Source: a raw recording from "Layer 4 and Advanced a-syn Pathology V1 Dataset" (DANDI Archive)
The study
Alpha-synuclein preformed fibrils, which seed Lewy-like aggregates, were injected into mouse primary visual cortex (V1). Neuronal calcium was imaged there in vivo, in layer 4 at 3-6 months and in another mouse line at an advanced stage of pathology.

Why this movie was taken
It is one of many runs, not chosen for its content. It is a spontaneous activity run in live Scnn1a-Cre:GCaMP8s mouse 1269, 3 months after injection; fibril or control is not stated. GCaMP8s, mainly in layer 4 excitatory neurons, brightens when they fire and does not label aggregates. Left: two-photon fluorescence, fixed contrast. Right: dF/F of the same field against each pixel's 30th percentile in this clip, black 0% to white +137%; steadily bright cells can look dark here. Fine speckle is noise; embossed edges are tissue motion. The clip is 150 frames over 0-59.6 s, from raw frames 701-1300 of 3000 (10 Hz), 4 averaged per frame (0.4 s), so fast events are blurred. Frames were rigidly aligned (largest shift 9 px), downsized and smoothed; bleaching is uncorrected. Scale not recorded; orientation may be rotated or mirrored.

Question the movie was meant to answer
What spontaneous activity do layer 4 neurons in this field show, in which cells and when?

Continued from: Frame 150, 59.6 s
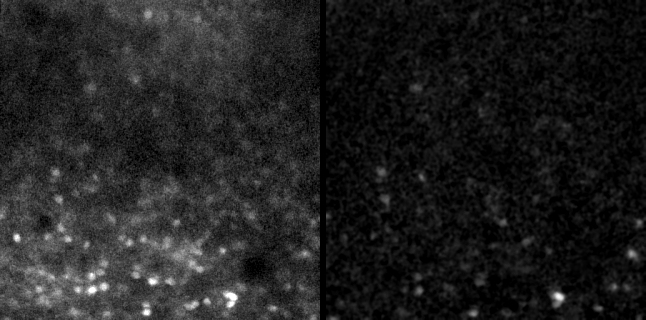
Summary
Layer 4 excitatory neurons combine thalamic input with recurrent excitation; each burst admits calcium, which GCaMP8s reports until it is cleared. Here scattered neurons fired in staggered bouts lasting about one to several seconds, with leadership passing among them. About a dozen were active at 0 s. Clear bursts followed at 4.8, 10.0 and 14.0 s and at 18.0-19.2 s, and two dense-zone cells strong at 0 s led again at 16.8 s. Between 17.6 and about 24 s the brain moved by roughly a soma width and settled slightly displaced. From about 25 s a largely different set was active, including cells beside the smaller gap.

The tight group beside the large vessel-like gap was active repeatedly from about 26 s. Within it a second soma jumped at 39.2 s as its neighbour weakened, and another large bout ran from 51.6 s, shrinking from about 56 s but still well above baseline at 59.6 s. Neighbours often rose or fell independently, probably because spiking inputs differed. Brain movement (notably 2.8, 17.6-24, 35.2-36.8 and 42.8 s) and drifting haze make the weak, field-wide changes uncertain.

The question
The movie answers this partly. Spontaneous activity was sparse, asynchronous and recurring, clearest in densely labelled somata, with weaker activity at the sparse margin. Two dense-zone neurons stand out at 0 and 16.8 s; neurons beside the smaller gap at 30.0-38.0 s; and the tight group at 40-44 and 52-59 s. Opposite changes in nearby compact somata while the brain was still, as at 25-28 s and 44-48 s, show that motion alone cannot explain the activity. Activity before 18 s and after 25 s should be read as two samples, probably from slightly different planes. No unambiguous field-wide burst appears, though averaging would hide fast synchrony. Spikes, exact cell counts and inputs are not resolved, and unknown treatment prevents any conclusion about alpha-synuclein.

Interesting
1. The active set changed almost completely at 18-25 s: of 56 cells with lasting activity, 15 were active only before, 40 only after and one in both. In another run from this mouse, 23 of 61 were active in both parts. The change coincides with a lasting brain displacement, and even inactive tissue looks slightly different afterwards, so a new focal plane is the likeliest main cause. Arousal accompanying movement could add to it, though running alone hardly drives V1 excitatory cells in darkness (PMC5030095). High confidence in the turnover, moderate in the plane shift. Test with volumetric imaging, pupil and running records over all 3000 frames.

2. The tight group fired repeatedly, with bouts lasting several seconds and at least two centres on different schedules. It may share input or recurrent connections, or contain unusually excitable cells; pathology is only speculation. High confidence in recurrence, low in cell count. Test with higher-resolution imaging, targeted recordings and post hoc aggregate staining.

3. Some cells rose together and then separated, such as the neighbours beside the smaller gap from 26.4 s and the dense-zone pair at 33.6-35.6 s, while two cells beyond the dense zone rose and fell together at about 37-43 s. Brief or slow shared drive could explain each. Low confidence from single episodes. Test neuropil-corrected correlations against time-shifted controls, then use single-cell optogenetics to test connections.

